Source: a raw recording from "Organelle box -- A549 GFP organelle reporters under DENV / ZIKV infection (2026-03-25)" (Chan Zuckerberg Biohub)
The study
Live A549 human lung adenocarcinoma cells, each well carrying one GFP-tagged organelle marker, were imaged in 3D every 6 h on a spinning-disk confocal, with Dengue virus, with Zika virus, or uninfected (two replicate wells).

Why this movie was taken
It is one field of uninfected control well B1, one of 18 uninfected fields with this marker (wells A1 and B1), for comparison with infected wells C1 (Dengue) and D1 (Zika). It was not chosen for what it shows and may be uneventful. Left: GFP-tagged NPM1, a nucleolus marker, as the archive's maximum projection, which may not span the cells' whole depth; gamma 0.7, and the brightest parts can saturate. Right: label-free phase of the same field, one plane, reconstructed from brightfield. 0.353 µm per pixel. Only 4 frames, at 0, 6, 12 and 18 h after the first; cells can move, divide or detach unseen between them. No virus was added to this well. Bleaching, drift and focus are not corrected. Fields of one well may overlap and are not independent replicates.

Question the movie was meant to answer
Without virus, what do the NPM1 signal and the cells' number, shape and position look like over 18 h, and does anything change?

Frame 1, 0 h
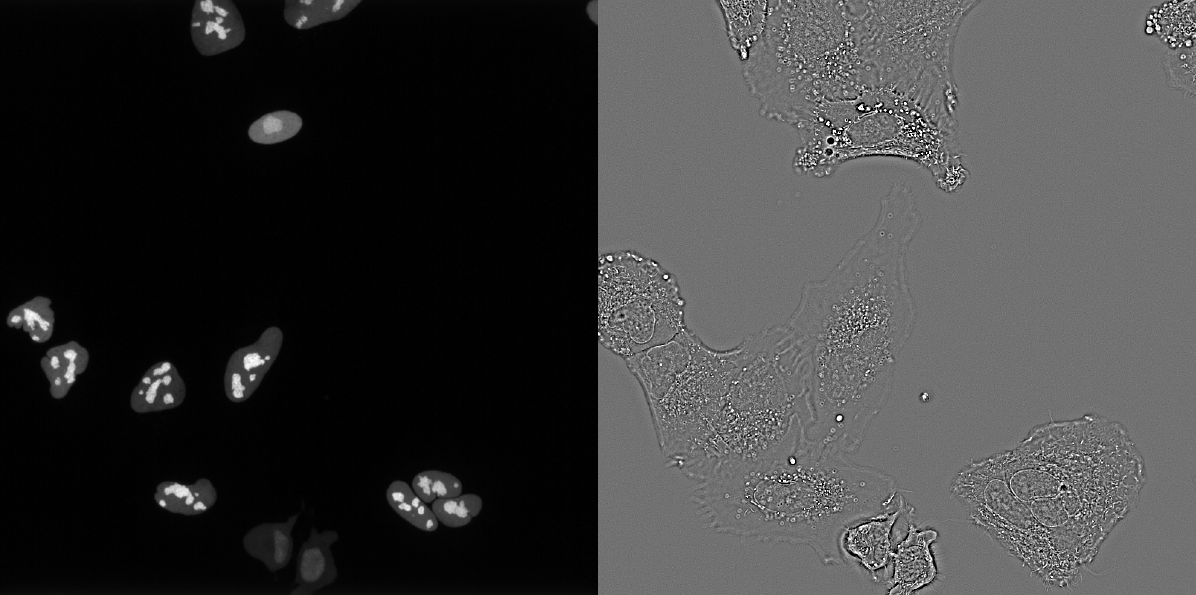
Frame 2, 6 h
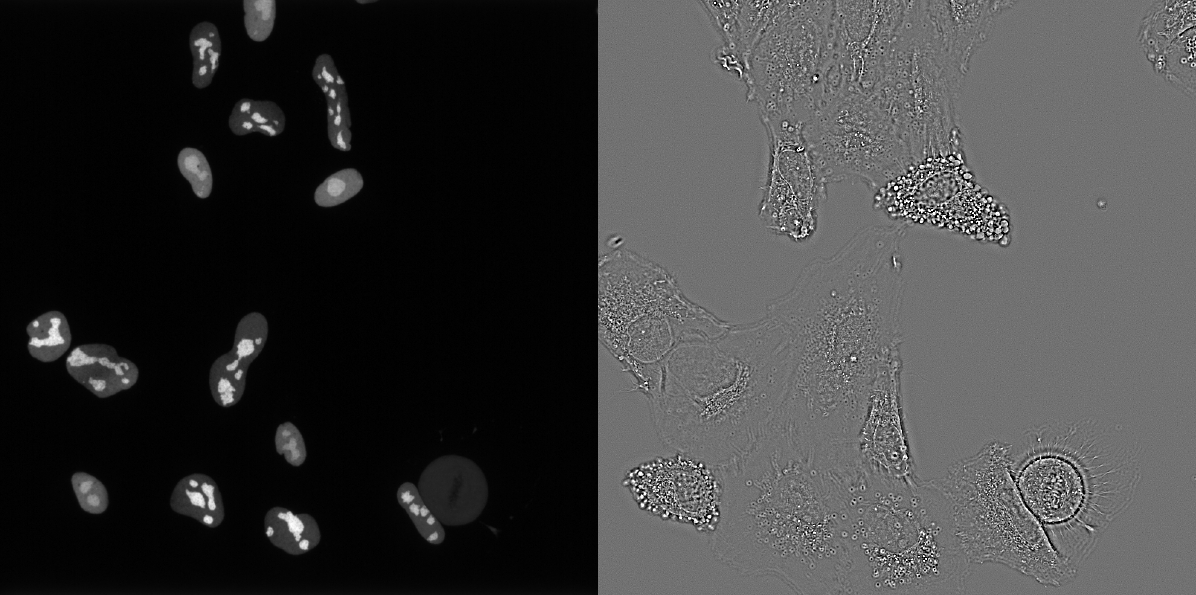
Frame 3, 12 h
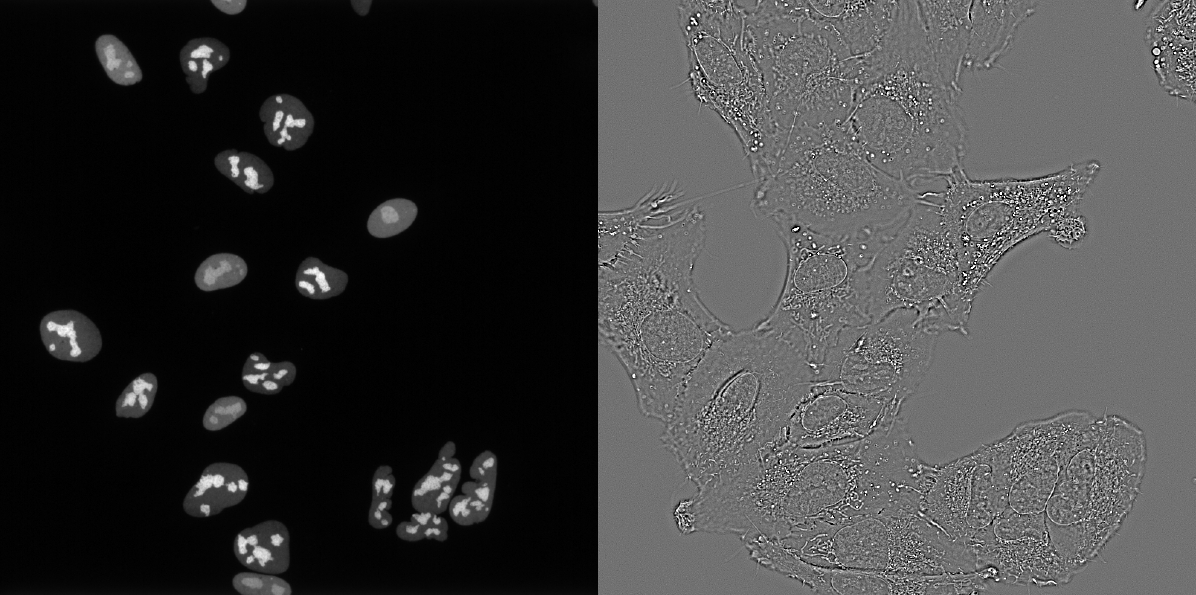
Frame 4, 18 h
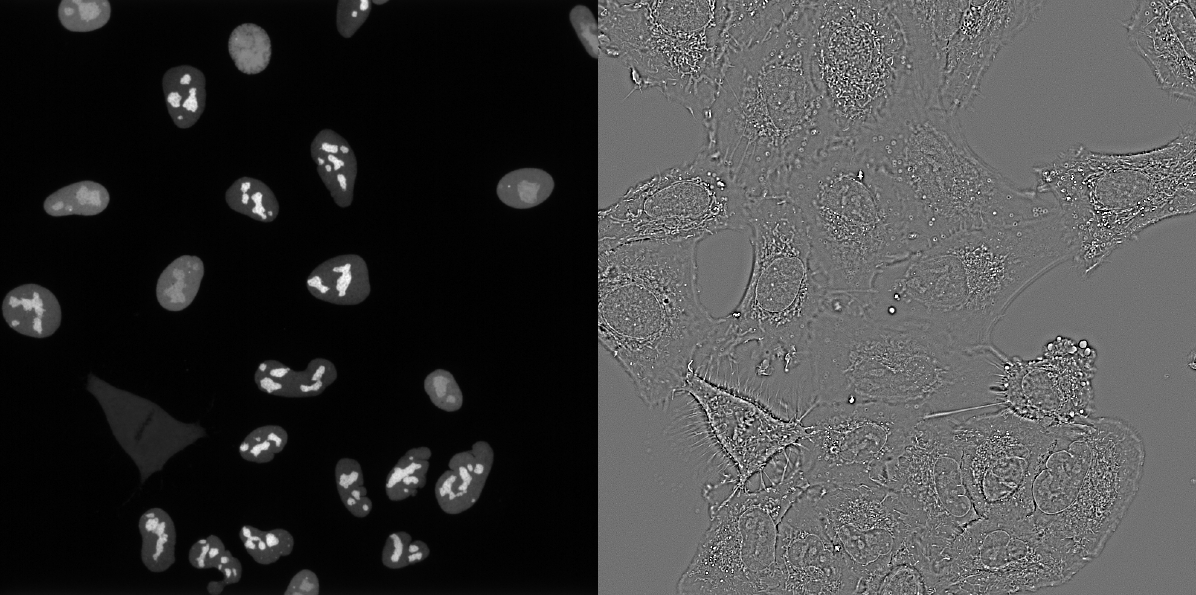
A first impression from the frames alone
An uninfected minority of nuclei holds NPM1 in a weakly partitioned state that can probably last for hours. Seen: some interphase nuclei have a bright nucleoplasm and faint nucleoli, while their neighbours have sharply bright, lobed nucleoli. They rise from one clear case at 0 h to about seven at 18 h. The earlier measurement found similar average nuclear NPM1, so the protein is shared out differently. Known: NPM1 exchanges with the nucleoplasm, and its release accompanies many nucleolar stresses. Inference: with no virus present, this could be a cell-cycle phase, lower rRNA synthesis, a subclone or mild stress. The nucleus beside the gap keeps an irregular nucleolus from 12 to 18 h, which does not suggest simple rounding and segregation after transcription arrest. It matters for the infected comparison because it could be mistaken for a viral effect.

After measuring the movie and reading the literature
Some nuclei hold a nucleolus protein weakly
In one uninfected field of lung-cancer cells, 14 of 59 nucleus views showed a nucleolus protein only about twice as bright in nucleoli as in the rest of the nucleus, instead of about four to eight times, and four such nuclei followed in two other fields stayed that way for 18 hours; why is untested.

A549 nuclei in this uninfected field come in two kinds. Most hold NPM1-GFP in bright lobed nucleoli over a dim nucleoplasm; a minority have a bright nucleoplasm and faint nucleoli. After undoing the display gamma, 14 of 59 nucleus views have a nucleolus/nucleoplasm ratio near 2, 45 lie at 3.6 or above, and none lie between 2.6 and 3.6. Mean and total signal do not differ detectably here, so the protein is shared out differently. Pooled over six movies, however, low nuclei are smaller and carry less total signal.

The cause is untested. No genotype, division, cell-cycle, rRNA or untagged-NPM1 measurement exists here, and the z-stacks were not available. A maximum projection could add haze in thick, contracted cells; it should not also halve the bright parts, and saturation, gamma and bleaching do not explain unlike neighbours in one frame.

The count of low nuclei rises from 1 to 8 as the field fills, but the fraction does not demonstrably rise.

All five other movies contain low nuclei: 15/88 in the same well, 3/70 and 1/81 in two overlapping fields of the other control well, 28/83 and 22/98 in one Dengue and one Zika field. A separate low mode repeats in three of the five. Virus is therefore not needed for the state, and it could be mistaken for a viral effect.

Persistence has narrow support. Four nuclei followed by eye, two uninfected and two in the Zika field, stay low at all four times. One belongs to a cell that lost its vesicles, spread and enlarged its nucleus at an unchanged ratio. Position-only links kept 16 of 25 low nuclei low, against 3.7 by shuffling; seven ended high and two intermediate, partly through mis-links, so switching is not excluded. Low nuclei neighbour each other more than expected overall, but not in the main field (2/20).

Low cells have coarser phase texture, and within the high class the ratio also falls with texture in all six movies. This graded link favours a physiological component.

I lean, at about 52%, to a minority cell type or sub-line in the reporter population; a long-lasting stress or low-synthesis state is a serious rival at about 33%. A cell-cycle stage fits poorly with 18 h of persistence, though a few grainy nuclei are probably prophase.

Stress-driven NPM1 release and ratio scores are known (PMC10723795; PMC5133708). What remains is an untreated A549 minority with a separated ratio, not found in a limited search; the record has no paper. Next: single-cell clones, sequencing of the tagged locus, and staining for untagged NPM1, fibrillarin and nascent rRNA.

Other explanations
1. Long-lasting physiological state, such as mild nucleolar or oxidative stress or low rRNA synthesis (about 33%). For: NPM1 leaves the nucleolus in stress (PMC5133708); low nuclei sit in coarser, often contracted or vesicle-covered cells; r also falls with phase texture inside the high class in 6 of 6 movies. Against: separated modes; one low nucleus stayed low after its cell lost vesicles and spread (n=1); some vesicle-covered cells are high.
2. Cell-cycle stage (about 6%). For: NPM1 disperses at mitotic entry; a few grainy nuclei are probably prophase; low nuclei are somewhat smaller when pooled. Against: four nuclei low for 18 h. No cell-cycle marker.
3. Concentration lowering partition (about 3%). Against: the low class has similar or less signal; within the high class total signal hardly tracks r. Untagged NPM1 is unseen.
4. Projection or optical artefact (about 6%). A nucleolus outside the projected depth would dim nucleoli but would not double the nucleoplasm. A maximum projection of a thicker, contracted cell could add haze to the nucleoplasm, and low cells are often contracted; but it should not halve the bright parts, and one low cell that spread flat stayed at 2.2. Z-stacks are needed. Gamma, bleaching and time excerpting do not explain low and high nuclei side by side in one frame; excerpting every 6 h does limit tracking.
5. Virus: cannot be the origin in uninfected wells; an added effect is not testable.

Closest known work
NEAREST, PMC10723795 (passages opened): eLife 2023; a nucleolar normality score from nucleolus/nucleoplasm ratios, and RPE1 cells with one endogenous NPM1 allele tagged with eGFP. Same: kind of readout and granular-component protein dispersing into the nucleoplasm. Differs: drug-induced, another line; the passages read report no standing untreated minority. Left as new: an untreated A549 minority with a separated low ratio, persisting 18 h in four nuclei.
PMC5133708 (passages opened): stress-induced nucleoplasmic NPM1 through glutathionylation, with differences between cells in redox change. Differs: applied stress, no standing two-class population in the passages read.
PMC5383266 (passages opened): where fluorescent C-terminal NPM1 mutants sit depends on mutant type and endogenous NPM1. Same: allele composition can change localisation. Differs: transfected leukaemia mutants that go to the cytoplasm; here ring medians are equal (0.67 v 0.67).
PMC11347172 (passages opened): shuttling platform in HeLa with NPM1-mCherry as nucleolar marker; no such minority in the passages read.
PMC7397901 (passages opened): nucleolar proteome map; nothing on this in the passages read.
PMC3595268 (not opened; abstract): UV makes NPM more nucleoplasmic.
Searches returned no report of this in unperturbed A549; one A549-specific search was refused.

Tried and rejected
First segmentation cut dim nucleoplasm and was redone. A first phase script failed on a formatting error and was rerun. Rise in low fraction: not supported. Clustering in the main field: absent. Equal NPM1-GFP amount in both classes: holds in the main field, not when pooled. Automatic tracking: 9 of 25 low links did not stay low and were not all resolved, so persistence rests on four nuclei followed by eye.

